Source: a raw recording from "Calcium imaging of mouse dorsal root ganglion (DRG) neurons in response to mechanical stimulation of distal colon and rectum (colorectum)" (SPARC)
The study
The authors image dorsal root ganglia (DRGs) still connected to the colorectum ex vivo, apply mechanical stimuli (distension, mucosal shear) and then chemicals to the gut, and map which neurons respond and in which ganglia.

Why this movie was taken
One of many routine recordings across mice, ganglia and stimuli, not chosen for what it shows. L1 DRG, female mouse, 18.2 weeks, saline group. The file name indicates mucosal shear (fluid flow along the colorectal lining); "Lyr2" may mean a second focal layer (unsure). VGLUT2 sensory neurons express GCaMP6f (brighter when calcium rises); only a small share of them serve the colon. Widefield. Top: fluorescence as deposited, reduced in size. Bottom: same field, aligned, each spot's rise over baseline relative to its surroundings (black none, white 4%), lightly smoothed in space and time. It hides field-wide changes; focus shifts, movement or debris can light it up, and rings or crescents are probably dust. 175 frames over about 35 s (timing inferred from this mouse's other recordings), one in 12 kept, so brief events may be missed. Stimulus onset and scale unknown.

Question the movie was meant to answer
Do any neurons in this ganglion change their calcium signal during colorectal mucosal shear, and if so where and when?

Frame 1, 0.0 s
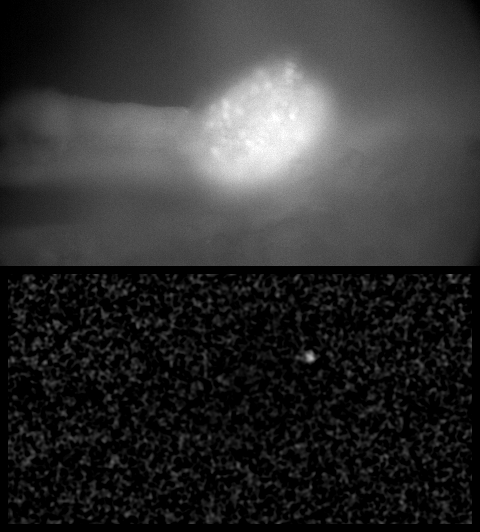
This L1 dorsal root ganglion packs the cell bodies of sensory neurons into an oval swelling, with a thick nerve or root bundle joining it at one end. Each neuron is pseudounipolar: one axon branch runs to a peripheral target, the other to the spinal cord. Most supply skin, muscle or other viscera, and only a few reach the colorectum. In those, shear along the lining is thought to open mechanically gated channels at the endings, directly or through epithelial signals. Spikes then travel to the ganglion, where they open voltage-gated calcium channels in the soma, and GCaMP6f brightens. The experiment asks which somata receive such traffic.

At rest the VGLUT2 neurons already glow, some resolved as round somata against haze from deeper cells, while the attached bundle is much dimmer. Resting brightness reflects indicator level and depth as much as calcium. One soma-sized spot near the ganglion margin, on the side away from the bundle, is already above its baseline; the rest of the ganglion is at noise level. This is probably one neuron with raised calcium, either firing spontaneously or already driven by a stimulus. With onset unknown, its later time course must separate these from a local focus or movement effect.

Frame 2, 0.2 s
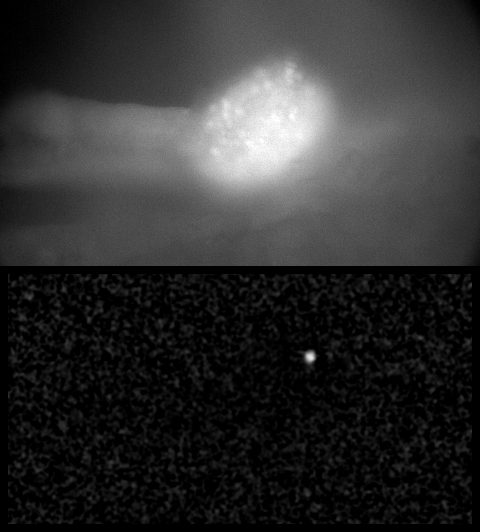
The single active neuron near the ganglion margin still holds raised calcium and may be climbing: its soma-sized signal is stronger and rounder than 0.2 s ago, close to the top of the 4% scale. Its neighbours and the attached bundle stay at noise level, which favours calcium entry into one cell over a tissue shift, since movement would usually light up several cell edges together. Part of the sharpening may come from the lower background noise in this frame.

If the rise is real, the soma is probably receiving a train of spikes, each opening voltage-gated calcium channels before the previous calcium load has been cleared. GCaMP6f adds these up over tenths of a second. The cell does not stand out in the raw fluorescence, as expected if haze from overlying or deeper neurons dilutes its change, so a few percent probably understates its response. Whether colorectal shear or spontaneous firing drives it remains open.

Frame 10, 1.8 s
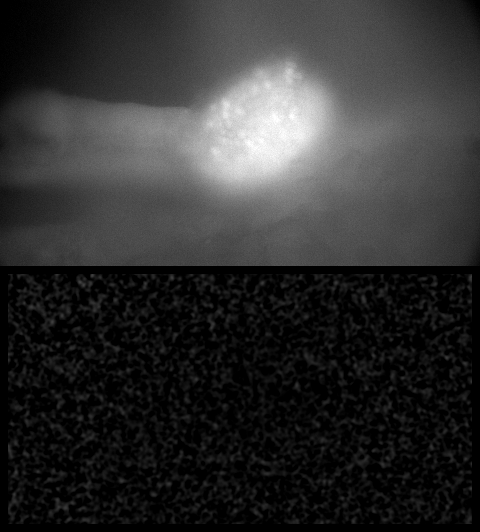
The active neuron has stopped firing, or nearly so, and is clearing its calcium. Its signal peaks around 0.4 s, falls to roughly half over the next half second or so, fades further by 1.2 s and is only a trace by 1.8 s. The fade stays within one soma-sized spot, and no adjacent cell edge brightens in exchange. That quick rise and slower, smooth decay fits a calcium transient much better than movement or focus drift.

Pumps and exchangers in the plasma membrane, with uptake into the endoplasmic reticulum and mitochondria, probably remove the calcium; GCaMP6f unbinding and the temporal smoothing also shape the decay. The spike train suggested earlier was therefore at most a short burst, and a single spike is possible. A neuron firing steadily throughout shear should have stayed raised, so this one either adapted quickly or fired spontaneously. No other neuron responds above noise.

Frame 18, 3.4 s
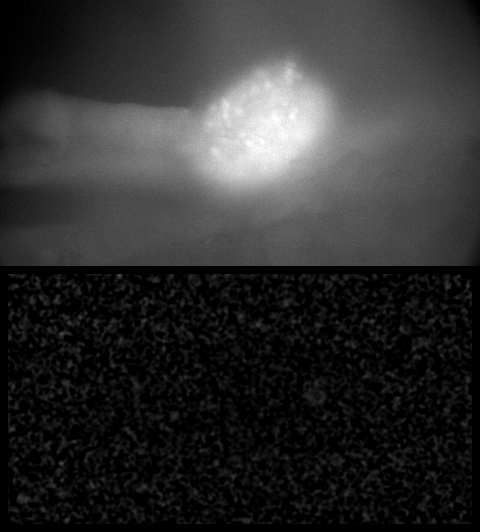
The neuron that fired first finishes clearing its calcium: the remaining trace fades to baseline by about 2.8 s, and the cell stays silent to 3.4 s. If shear is already under way, it is not driving this neuron continuously.

A second source begins to rise from about 2.6 s and is faint but clear over several frames by 3.4 s. It also lies in the half of the ganglion away from the bundle, but about four soma widths from the first neuron, so it is not that cell firing again. It is roughly twice as wide as the first neuron's spot and only a small fraction as strong, as expected of a soma below the focal plane whose light is spread and diluted by tissue above it. This is probably a deeper neuron taking up calcium. Its slow, steady build over almost a second suggests several spikes rather than one, although blur and temporal smoothing limit that reading. The other somata and the bundle stay at noise level.

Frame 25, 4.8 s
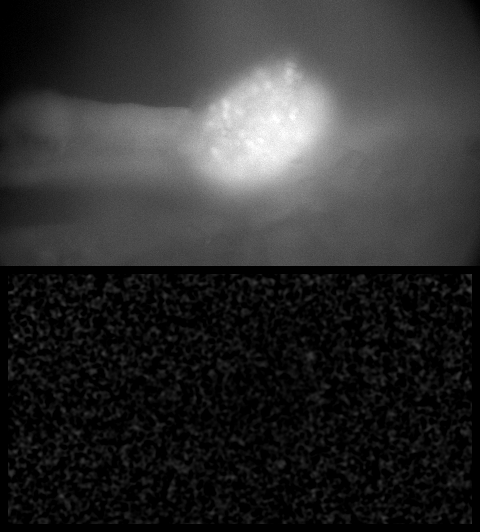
The neuron that fired first has fired again. Its calcium begins to rise at 4.2 s, peaks near 4.6 s at a little under a third of its opening peak, and is falling by 4.8 s. The signal returns to exactly the same soma-sized spot, so this is the same cell and not a newcomer; it looks smaller only because the rise is weaker. A smaller transient suggests fewer spikes, or spikes farther apart, than in the opening burst. In a similar mouse ganglion preparation, GCaMP6f separated individual spikes up to about 4 Hz (PMC6513768), so one or a few spikes would suffice.

The blurred patch, probably a deeper neuron, stays raised from about 3.4 to 4.4 s and is fading by 4.8 s without ever sharpening. It was well up before the first neuron resumed, and it did not brighten when that neuron was strongest at the start, so it is not simply that cell's scattered light. Two sources on the same side of the ganglion are therefore active within a couple of seconds of each other. That could reflect a shared stimulus or chance overlap of spontaneous firing. The other somata and the bundle remain at noise level.

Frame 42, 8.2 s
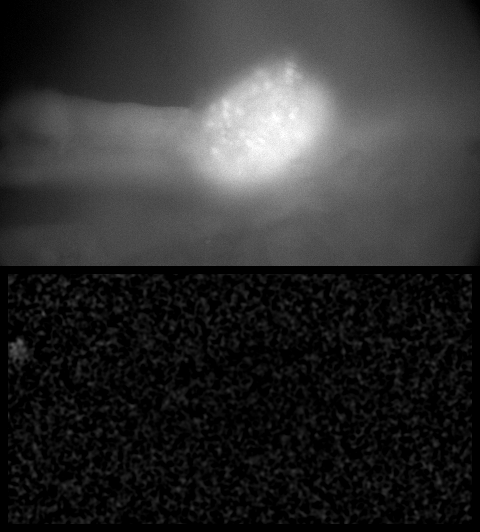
The first neuron fires a third time, more strongly than at 4.6 s. Its calcium has not quite reached baseline when it climbs again from 5.2 s; it peaks at 5.6 to 5.8 s, at just over half the opening level, and is back to baseline by about 7.4 s. Three transients in one compact spot make a chance focus shift unlikely, so this is probably a neuron receiving short, separate bursts of spikes. The last two peaks are only about 1.2 s apart, after a gap of about four seconds, so the firing is irregular. The larger rise could mean more spikes, or spikes closer together, than in the second burst.

The blurred patch rises weakly again near 5.4 s and is gone by about 7 s. Part of this could be a second small burst in the deeper neuron.

By 8.2 s the resolved somata are essentially at noise level. A faint patch appears outside the ganglion, along the bundle's margin at the field edge. It is broader than a soma and irregular, so slight tissue movement or drifting material is likelier than axonal calcium. Repeated bursting fits either intermittent shear drive or spontaneous activity.

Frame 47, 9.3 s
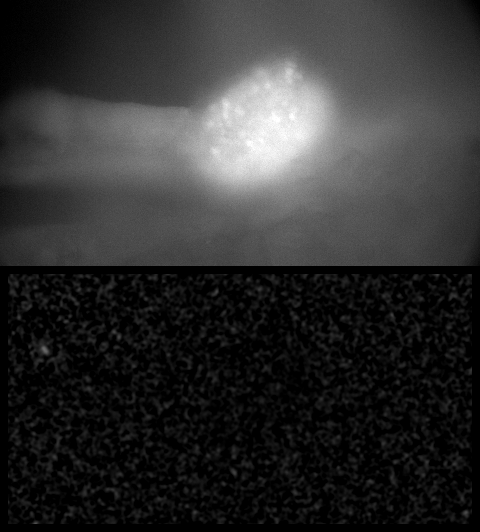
The ganglion's neurons stay quiet: no soma rises clearly above noise between 8.2 and 9.3 s, and neither the first neuron nor the deeper, blurred source resumes. About three and a half seconds have passed since the first neuron's last peak, so its three transients have not become a regular rhythm. If shear is under way, it is not holding any focal-plane neuron in detectable sustained firing.

The only change is the patch at the far end of the bundle, which travels toward the ganglion along the bundle's margin, shrinking to a compact spot as it goes. It covers several soma widths in about a second. Spikes, even in slow C-fibres, would cross the field within milliseconds, and axonal calcium should brighten a length of fibre rather than a moving dot. This is therefore most likely a particle drifting in the bath and coming into focus. A slow calcium wave in glia is possible but less likely.

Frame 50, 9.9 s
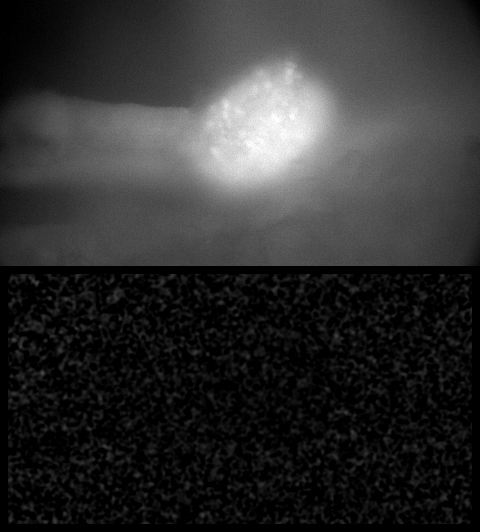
The ganglion's neurons remain silent: from 9.3 to 9.9 s no soma rises above noise, and the first neuron stays at baseline. It has now been quiet for about four seconds since its last peak, as long as the gap between its first and second transients, so a further burst would not be surprising but does not come. If shear is in progress, it is not producing a detectable response here, although brief firing in deep cells could still be missed.

The compact spot over the bundle's margin dims almost in place by 9.5 s and is gone by 9.7 s, without reaching the ganglion, and no soma brightens after it. A particle leaving focus would vanish like this, and temporal smoothing could leave a brief trace at its last position. Fading in place would also suit the end of a small glial calcium event, so the particle reading remains likelier, mainly because of the earlier travel, but is not proven.

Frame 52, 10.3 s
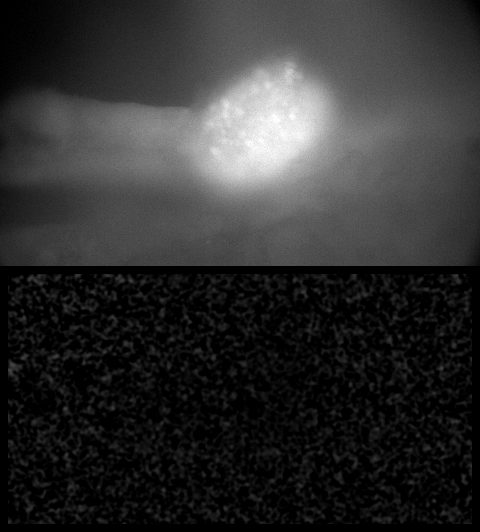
The ganglion's neurons stay at baseline: from 9.9 to 10.3 s no soma rises above noise, and the first neuron does not resume. It has now been quiet for more than four seconds since its last peak, ample time for it to clear its calcium and fire again if something were driving it steadily. This adds a little to the case against continuous shear drive of the neurons in focus, but cannot separate spontaneous firing from a stimulus that has paused or not yet begun.

At 10.3 s a very faint trace appears at the far end of the bundle, at the field edge, near where the earlier moving patch entered. It is barely above the noise and is more likely slight tissue movement or another drifting particle than calcium in axons, and nothing in the ganglion accompanies it.

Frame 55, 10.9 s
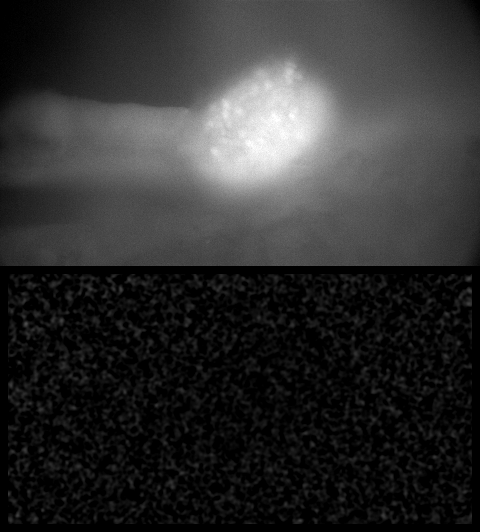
The ganglion's neurons remain at baseline: from 10.3 to 10.9 s no soma rises above noise, including the first neuron. That cell has now gone about five seconds since its last peak without another detectable burst. Its three transients therefore look like one episode of irregular firing lasting some six seconds, whether spontaneous or set off by a brief stimulus, rather than the start of sustained firing. Single spikes in this cell, or activity in deeper neurons, could still be too small to see.

The faint trace at the far end of the bundle sinks into the noise by about 10.7 s without travelling toward the ganglion, so it gives no evidence of calcium activity in the axons. A faint crescent at the opposite field edge, well away from the ganglion, is probably dust and not a cell.

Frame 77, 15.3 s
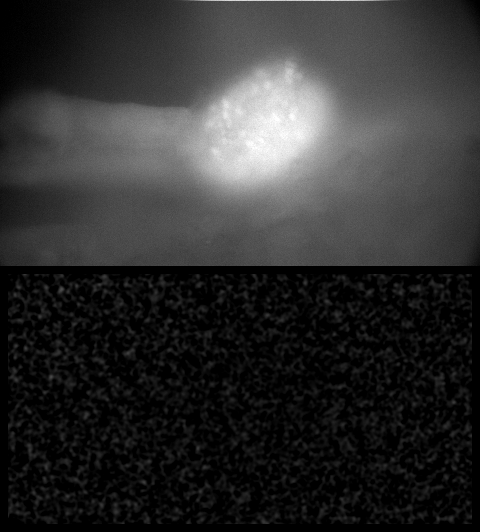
The ganglion's neurons stay silent throughout this longer interval: no soma rises above noise from 10.9 to 15.3 s. The first neuron has now been quiet for almost ten seconds since its last peak. The activity so far therefore amounts to three transients in one resolved neuron and a weak, blurred rise from a probable deeper one, all within the first seven seconds. If shear is running, neurons in focus are not detectably following it, although brief events between sampled frames or in deep cells could be missed.

The one moving signal is not neuronal. A faint spot just outside the ganglion, near its junction with the bundle, appears at about 12.7 s, lies farther along and away from the ganglion at 13.9 and 14.5 s, and is gone by 15.3 s. A spot crossing cell-free surroundings is most likely a particle carried by bath flow. Its course runs broadly from the bundle side past the ganglion, which strengthens the particle reading of the earlier moving patch over a glial wave.

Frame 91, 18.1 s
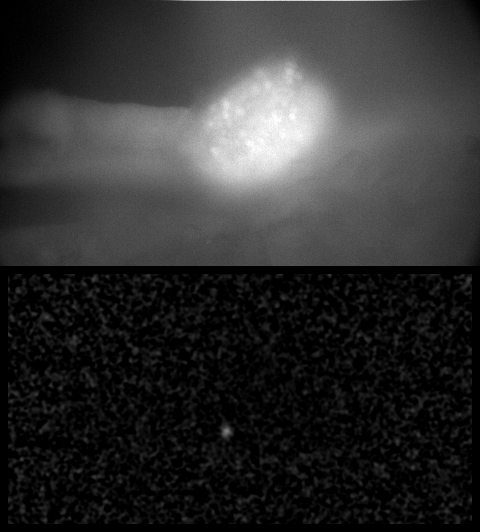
A second resolved neuron has become active, after about nine seconds of silence in the ganglion. Its soma-sized spot lies toward the bundle end, near one margin of the ganglion, well away from the first neuron and the blurred patch. Its signal starts to emerge at about 16.7 s, is faint at 17.1 s, peaks at 17.9 s and is about as strong at 18.1 s, at roughly 40% of the 4% scale. It stays in place as it grows, unlike the drifting particles, and the neighbouring somata and bundle remain at noise level.

Calcium that builds for about a second and then holds suggests several spikes, with entry keeping pace with clearance, rather than one spike already decaying. The smoothing also stretches this time course. The soma is not distinct in the raw fluorescence, so it may lie deeper, its signal diluted by haze. One late cell firing alone could be a colonic afferent recruited by shear or a spontaneous burst; its duration from here will help.

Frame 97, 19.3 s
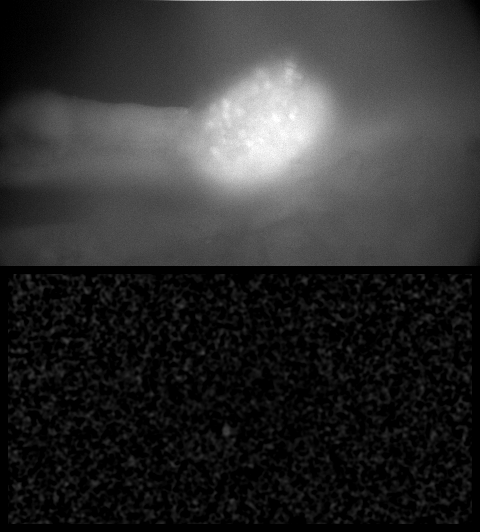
The second neuron held its calcium raised for about a second and is now partly clearing it. Its signal stays near the 18.1 s level until about 18.7 s, weakens by 18.9 s, and has fallen to about half of its peak by 19.3 s. It never leaves its soma-sized spot near the bundle end of the ganglion, which fits a cell better than a drifting particle.

This plateau supports the earlier reading of several spikes: calcium entry probably matched extrusion for a while, then firing slowed or paused and pumps took over. The first neuron, by contrast, began to fall soon after each of its peaks. Slow clearance or calcium released from internal stores could also prolong the signal, and smoothing rounds off both ends.

No other soma, including the first neuron, rises above noise. A burst lasting one to two seconds in one cell could be a rapidly adapting or brief shear response, but spontaneous firing remains equally possible without the stimulus timing.

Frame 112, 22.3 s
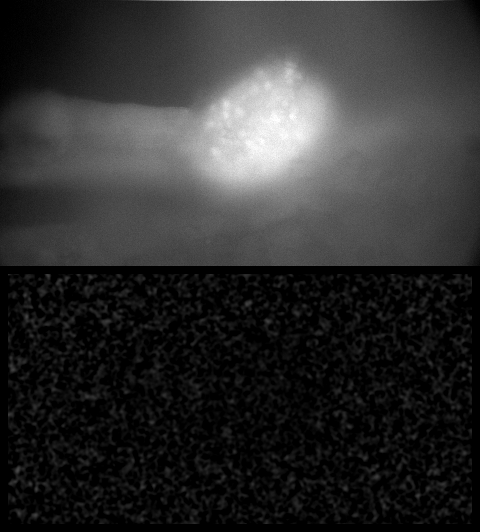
The second neuron keeps firing, more weakly and irregularly, before it finally begins to recover. From about half of its peak at 19.3 s its calcium rises again at 19.5 s, dips, rises at 20.3 s and again slightly near 21.1 s. It then falls to a low shoulder that is still just above baseline at 22.3 s. A few more spikes or short bursts, roughly a second apart, probably reopened voltage-gated calcium channels each time before the earlier load was cleared. The individual bumps are small, so noise could account for some of them, but the signal stays raised in one place throughout.

The earlier estimate of a one-to-two-second burst was therefore too short: the cell has been active for almost six seconds, the longest so far. That is closer to what a colonic afferent under shear might do. Mouse mucosal afferents are generally silent at rest and fire a brief burst when the lining is lightly stroked (PMC6288476). The first neuron stays at baseline and no other soma joins in, and spontaneous bursting remains possible.

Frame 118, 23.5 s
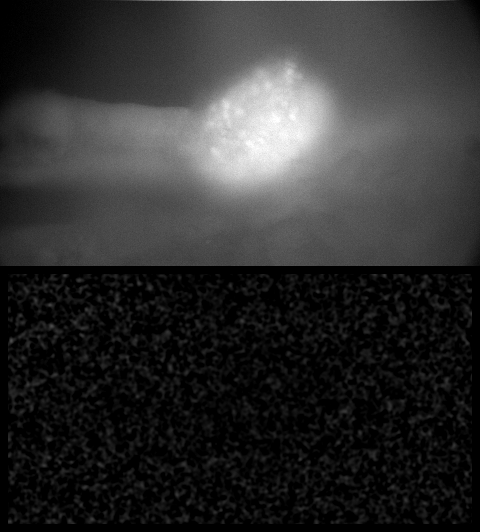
The second neuron completes its recovery: the last of its raised calcium clears between 22.3 and about 22.9 s, and it is at baseline by 23.5 s. Its active episode has lasted about six seconds in all, from its first rise near 16.7 s. No other soma or stretch of the bundle rises clearly above noise.

The active cells have now all returned to baseline, so none shows a lasting calcium load. Each probably received a limited number of spikes and then cleared the calcium. If shear is still running, it is not holding any of them in detectable firing. Adaptation of the colonic endings, a stimulus that has stopped, and spontaneous bursts that have ended would all look the same here.

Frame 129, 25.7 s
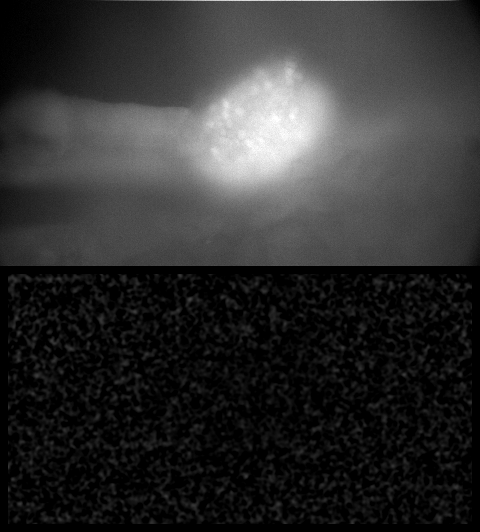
The ganglion's active neurons stay at baseline from 23.5 to 25.7 s: neither the first nor the second neuron resumes, and no other soma or stretch of the bundle rises clearly above the frame-to-frame noise. The second neuron has now been quiet for almost three seconds, longer than the gap of about a second between its successive rises. This supports the view that its firing has ended, or dropped to spikes too sparse to detect.

The first neuron has been quiet for about twenty seconds since its last peak. The two resolved cells have thus fired in separate episodes, one with three distinct transients and the other with a single long, uneven one. A stimulus shared by both might be expected to recruit them together, but colonic afferents with different thresholds, adaptation or receptive fields could respond one by one. Without the stimulus timing, neither the staggering nor the silence decides between shear and spontaneous firing.

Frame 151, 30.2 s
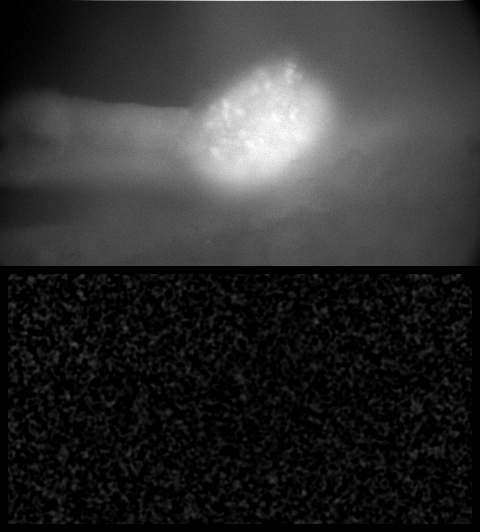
Neither of the two neurons that fired earlier resumes from 25.7 to 30.2 s. The second has now been at baseline for about seven seconds and the first for more than twenty. Long gaps between isolated episodes suggest that these somata receive spikes only rarely, with calcium otherwise held at rest by extrusion and little entry.

One well-resolved soma between the ganglion's middle and its bundle end may be creeping upward. Its rise, only a few tenths of a percent, is hard to see in any single frame but has stayed mostly above its early level for several seconds. It could be slow calcium accumulation from sparse firing, or a slight change of focus on a bright cell.

The quiet elsewhere says nothing about afferents with somata too deep to resolve or in other ganglia, and single spikes could fall below the noise. A rise shared by the whole ganglion would also be hidden, because each spot is compared with its surroundings, although the raw fluorescence shows no obvious overall brightening.

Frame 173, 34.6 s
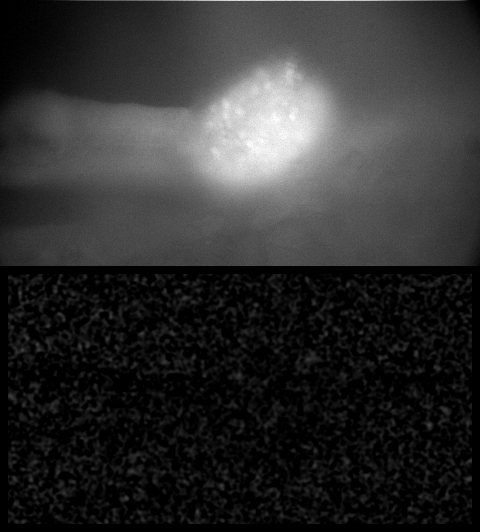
The first neuron is probably taking up calcium again. A faint, soma-sized rise emerges at 34.4 s and is clear of the noise at 34.6 s, at the same spot as its earlier transients, after almost thirty seconds of silence. It is only about a fifth of the opening peak, so it would fit one or a few spikes. Slight tissue movement, which accompanies a small dimming of the whole field just after 30 s, could contribute, but it began several seconds earlier and does not light neighbouring cells in the same way.

The well-resolved soma nearer the bundle end continues its slow climb, reaching about 0.6% near 33 s. Other bright somata do not follow it, which favours a change in that cell over a general focus shift, but movement cannot be excluded and no discrete transient appears.

So far, two resolved neurons have fired, the first in three transients between 0 and 6 s and the second from about 17 to 22.5 s, plus a blurred, probably deeper one at about 3 to 6 s. None held a sustained high response, and without the stimulus timing these could be brief shear responses or spontaneous bursts.

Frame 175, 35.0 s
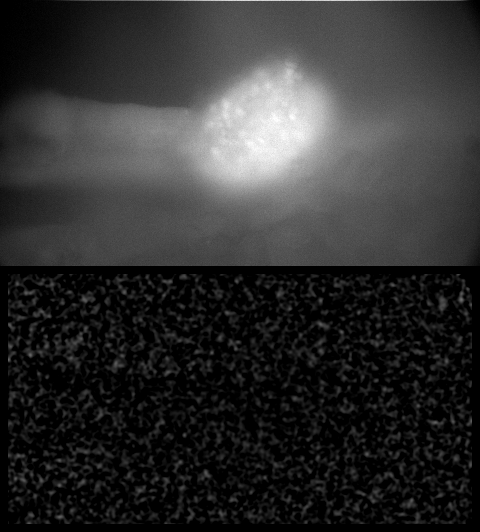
The ganglion ends the recording with the first neuron's calcium probably still slightly raised. The rise seen at 34.6 s holds at 34.8 s and remains detectable, a little lower, in the average over its soma at 35.0 s, although background noise rises across the whole field in that last frame, probably because the smoothing has fewer frames to average at the end. Its persistence at the cell's own position makes chance flicker less likely and fits one or a few spikes, but the recording stops before the decay that would confirm a transient.

The faint blotches over the bundle and at the opposite field edge in this last frame are no stronger than that noise and are not evidence of axonal calcium. The count therefore stays at two resolved neurons and one probable deeper one, with brief bursts or an episode of a few seconds. None shows strong sustained firing, and stimulus timing or repeat trials would be needed to link any of them to colorectal shear.

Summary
This L1 ganglion houses the somata of VGLUT2 sensory neurons, whose axons link peripheral targets to the spinal cord. In the few that serve the colorectum, shear is thought to depolarise endings. Spikes then reach the soma and open voltage-gated calcium channels, and GCaMP6f brightens until pumps and exchangers clear the calcium.

Two resolved neurons fired. The first, near the margin away from the bundle, was already raised at 0.0 s, peaked at 0.4 s (about 4%), and fired again at 4.6 and 5.7 s; a small rise at the same spot from 34.4 s is probably the same cell once more. The second, toward the bundle end, rose from about 16.7 s, held its calcium for about a second, rose weakly several more times and reached baseline at about 22.9 s. A broad, faint patch about four soma widths from the first neuron was raised from 2.6 to about 6 s, probably a deeper cell. One resolved soma nearer the bundle crept up by about 0.6% between roughly 20 and 33 s, of uncertain cause. The moving spots at 8–10 and 13–15 s were probably drifting particles.

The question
The movie answers partly. Some neurons changed their calcium: the first at 0–2.8, 4.2–7.4 and probably 34.4–35.0 s, on the side away from the bundle; the second at 16.7–22.9 s, near the bundle end; and probably a deeper cell at 2.6–6 s, also on the far side. No neuron in focus held a strong, sustained response.

Whether shear caused any event is not answered here, because stimulus onset is unknown and the first cell was active when recording began. Other recordings of this ganglion help a little. In its other shear recording, at another focal layer, a soma at nearly the same place as the second neuron was active at about 15.5–21.5 s, close to the timing here, which hints at stimulus locking. The first neuron's place was silent in that recording, though it lit up strongly in the same layer during distension, so its firing is less clearly tied to shear. Deep cells, single spikes and ganglion-wide rises could be missed.

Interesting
1. The second neuron was active for about six seconds, starting about a second apart, in both shear recordings of this ganglion, and its place was active during both distension recordings too. Mouse mucosal afferents are usually silent at rest and burst when the lining is stroked, and muscular-mucosal afferents respond to both stretch and mucosal distortion (PMC6288476). It could be of the second kind. Confidence is low to moderate: two shear recordings, a small shift between focal layers, and no stimulus record. Repeated, timed shear in one focal plane would test it.

2. The first neuron fired in separate transients that each decayed at once, whereas the second neuron's calcium held and repeatedly partly rebounded. In a similar preparation GCaMP6f followed single spikes up to about 4 Hz (PMC6513768), so the second cell probably received a longer train, though slower clearance or store release could contribute. Confidence is high in the difference, low in the cause. Evoking matched spike trains in both cells, then blocking store release, would separate these.

3. Each resolved neuron rose without detectable activation of its immediate neighbours. Gap-junction-mediated neuron–neuron interactions in mouse ganglia increase after injury or inflammation, and neuron–glia dye coupling was absent in 3-month-old mice but present in some neurons from 8 months (PMC9916822), so coupling may be weak here. Confidence is low, given few events and haze. Stimulating single neurons with and without gap-junction blockers, and after colonic inflammation, would test it.

